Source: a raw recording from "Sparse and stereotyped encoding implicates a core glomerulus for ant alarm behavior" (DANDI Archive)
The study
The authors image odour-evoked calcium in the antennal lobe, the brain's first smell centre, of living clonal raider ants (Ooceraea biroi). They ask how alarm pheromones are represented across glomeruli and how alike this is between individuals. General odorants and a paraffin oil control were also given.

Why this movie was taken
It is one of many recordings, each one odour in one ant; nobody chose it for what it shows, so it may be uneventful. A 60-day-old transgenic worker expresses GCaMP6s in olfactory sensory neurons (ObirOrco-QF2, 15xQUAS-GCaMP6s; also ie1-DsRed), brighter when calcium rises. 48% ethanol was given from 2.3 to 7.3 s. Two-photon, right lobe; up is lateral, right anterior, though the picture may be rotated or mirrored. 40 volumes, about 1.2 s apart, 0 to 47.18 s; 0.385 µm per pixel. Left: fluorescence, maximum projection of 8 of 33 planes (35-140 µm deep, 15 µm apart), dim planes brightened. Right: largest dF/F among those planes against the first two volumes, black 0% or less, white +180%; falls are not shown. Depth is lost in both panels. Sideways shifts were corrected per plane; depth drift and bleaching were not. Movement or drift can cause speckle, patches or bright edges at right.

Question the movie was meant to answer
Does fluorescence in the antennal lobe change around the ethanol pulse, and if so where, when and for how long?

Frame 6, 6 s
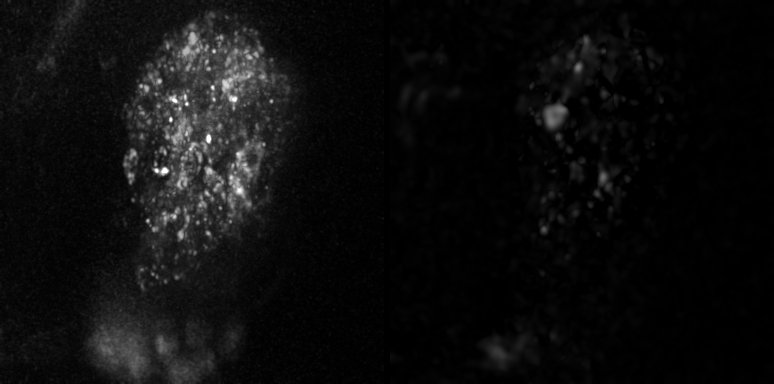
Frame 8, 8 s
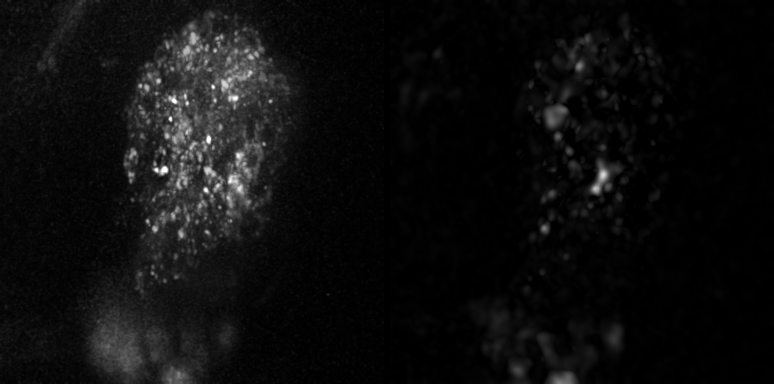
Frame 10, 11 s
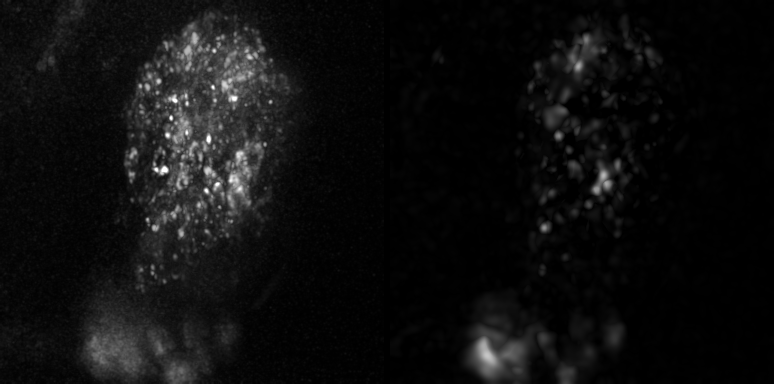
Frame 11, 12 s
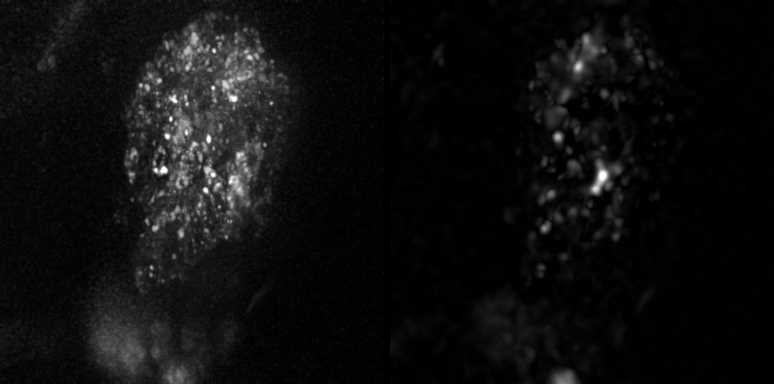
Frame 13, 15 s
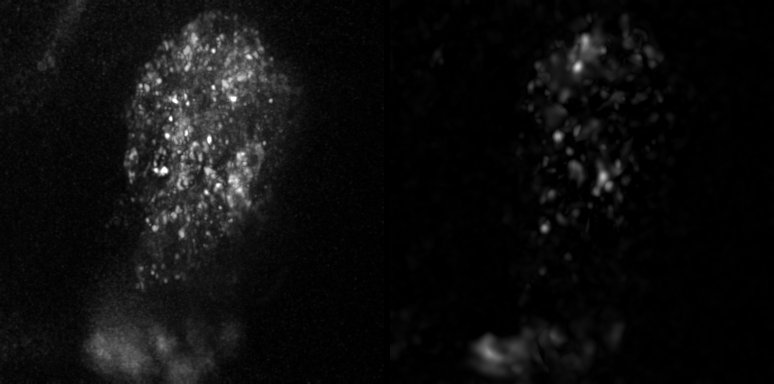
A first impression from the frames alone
A single glomerulus-sized territory takes in calcium during ethanol and then recovers. Seen: a filled, sharply bounded patch is absent at 4 s, appears at 5 s, is brightest at 6 s, then fades in place until it is almost gone by 17 s and does not return. It keeps its outline while the flank cluster and outside bodies swing, so displacement explains it poorly. Known: sensory neurons sharing a receptor generally converge on one glomerulus. Inference: concentrated ethanol drives very few sensory inputs in the sampled planes, perhaps one receptor class. A valve or airflow effect or spontaneous firing remains possible in one trial.

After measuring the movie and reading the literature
Ethanol smell briefly lights one spot in ant
In one recording, a single spot about 9 micrometres wide in an ant's smell centre brightened during an ethanol puff and faded over about ten seconds; it looks like an ordinary smell response, but no second trial or oil control could confirm that ethanol caused it.

What could not be tested comes first. There is no oil or air control, no readable ethanol repeat in this ant, and depth is collapsed. Whether ethanol caused the event, and which glomerulus it was, stay inferred.

What is seen, in one movie: a filled spot 8.5 um wide is absent at 3.6 s, reaches 32% dF/F at 4.8 s and 61% at 6.0 s, then decays with a time constant of 6.2 s to about 5%. Glomeruli generally collect axons sharing a receptor (established knowledge), and this is how a selective response would look. A template for fast rise and slow decay finds exactly one event in the lobe, here, at frame 5, and the left panel shows the same rise more strongly here than anywhere else in the lobe.

Could the processing make it? The right panel takes the largest dF/F over eight planes and hides falls, so depth drift can create bright specks, and this movie drifts from frame 3. Most other bright specks rise and stay up; one to three drift components explain 36-96% of four of them but only 9-37% of the spot. Against this, five components explain 77% of the spot, and single-frame steps as large occur elsewhere. No global change accompanies onset. I put a real local calcium event at 80%.

For an odour cause: in the five movies without a whole-lobe depth jump, every template event begins at frames 5-9 and none at frames 10-30, and the latency resembles that of 3-hexanone responses. Of three ants given ethanol, two show a compact event: this one and a 7 um blob in rec_15994476, but at different places. The third shows none, in a flickering movie. The same position repeats in 0 of 5 movies. The same-ant ethanol trial is ruined by a depth jump, and the same-ant ethylpyrazine trial shows nothing there but has no positive control. I put an ethanol cause at 60%; solvent or air flow, and chance firing, remain open.

'One receptor class' and 'single' are not supported beyond the sampled planes: 25 of 33 are unseen.

The source paper could not be opened. The nearest paper opened, PMC11265976, says this panel, ethanol included, gave robust responses in the earlier study, and counts ethanol-activated glomeruli itself. What remains new is one spot's place and time course in one trial: an ordinary example of what the experiment records. Plane-by-plane ethanol and oil trials in this ant would settle cause and sparseness.

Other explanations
(1) Depth drift or movement, about 12%. FOR: baseline correlation falls from 0.99 to about 0.89 with a step at frame 3; flexible drift regression with 5 components explains 77% of the patch. AGAINST: with 1-3 components it explains 9-37% of the patch but 36-96% of four other bright spots, which mostly rise and stay up; no global change at frames 4-5 (frame-to-frame correlation 0.973, 0.967); patch filled and transient. (2) Spontaneous firing that happened to fall in the pulse, about 10%. FOR: one trial; spontaneous events reported in pupae of this species (PMC13733831 abstract). AGAINST: 0 template matches at onset frames 10-30 in 5 movies, a limited sample. (3) Response to air flow, valve or solvent, about 12%. No control here excludes it. Weakly against: the registered place in this ant's ethylpyrazine trial shows only a lasting 12-18% in frames 3-9, like its ring, but that movie drifts and no event of any kind passed the template, so it had no positive control. (4) More ethanol-responding glomeruli in the 25 unsampled planes: compatible with the best reading and not excluded; it defeats only the word 'single'.

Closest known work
Nearest: PMC11265976 (opened, keyword passages). Same: species, transgenic line, whole-lobe GCaMP6s imaging, 48% ethanol; counts ethanol-activated glomeruli and finds no age effect (captioned as Figure S3, not viewable); ethanol activated none of its six focal glomeruli. Differs: separate dataset (000773), required responses in at least two trials, no ethanol glomerulus located in the passages read. Left as new: only this one spot's position and time course in one trial. PMC2841603 (opened, passages): carpenter ant projection neurons respond glomerulus by glomerulus to aliphatic odours with return over seconds; other species, cell type, odours. PMC13733831 (short abstract record read): spontaneous calcium events in pupal sensory neurons; basis of a rival. PMC3527413 (opened, passages): fly attraction to ethanol needs Orco; behaviour, no glomerular map in the passages read.

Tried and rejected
Same ant's second ethanol trial (rec_15990912): rejected as evidence either way. The lobe jumps in depth at frame 5 (baseline correlation 0.945 to 0.818, recovering by frames 18-20), different structures come into view, and the registered patch (70%) equals its ring (71%). Its template matches, including one at frame 21, are not counted for the same reason. Third ant's ethanol (rec_16004244): whole-lobe flicker at frames 3-5 and 7 and no event. Treating the second ant's blob as the same identified glomerulus: rejected, positions differ. Late index peaks in the 3-hexanone movie: one-frame movement at frame 30 beside an already active spot. Late index peak of 39 in rec_15994476: ragged jumps, fails the template. Uniqueness of the step size alone: rejected. The 33-plane check proposed by the first reader cannot be done with these files.

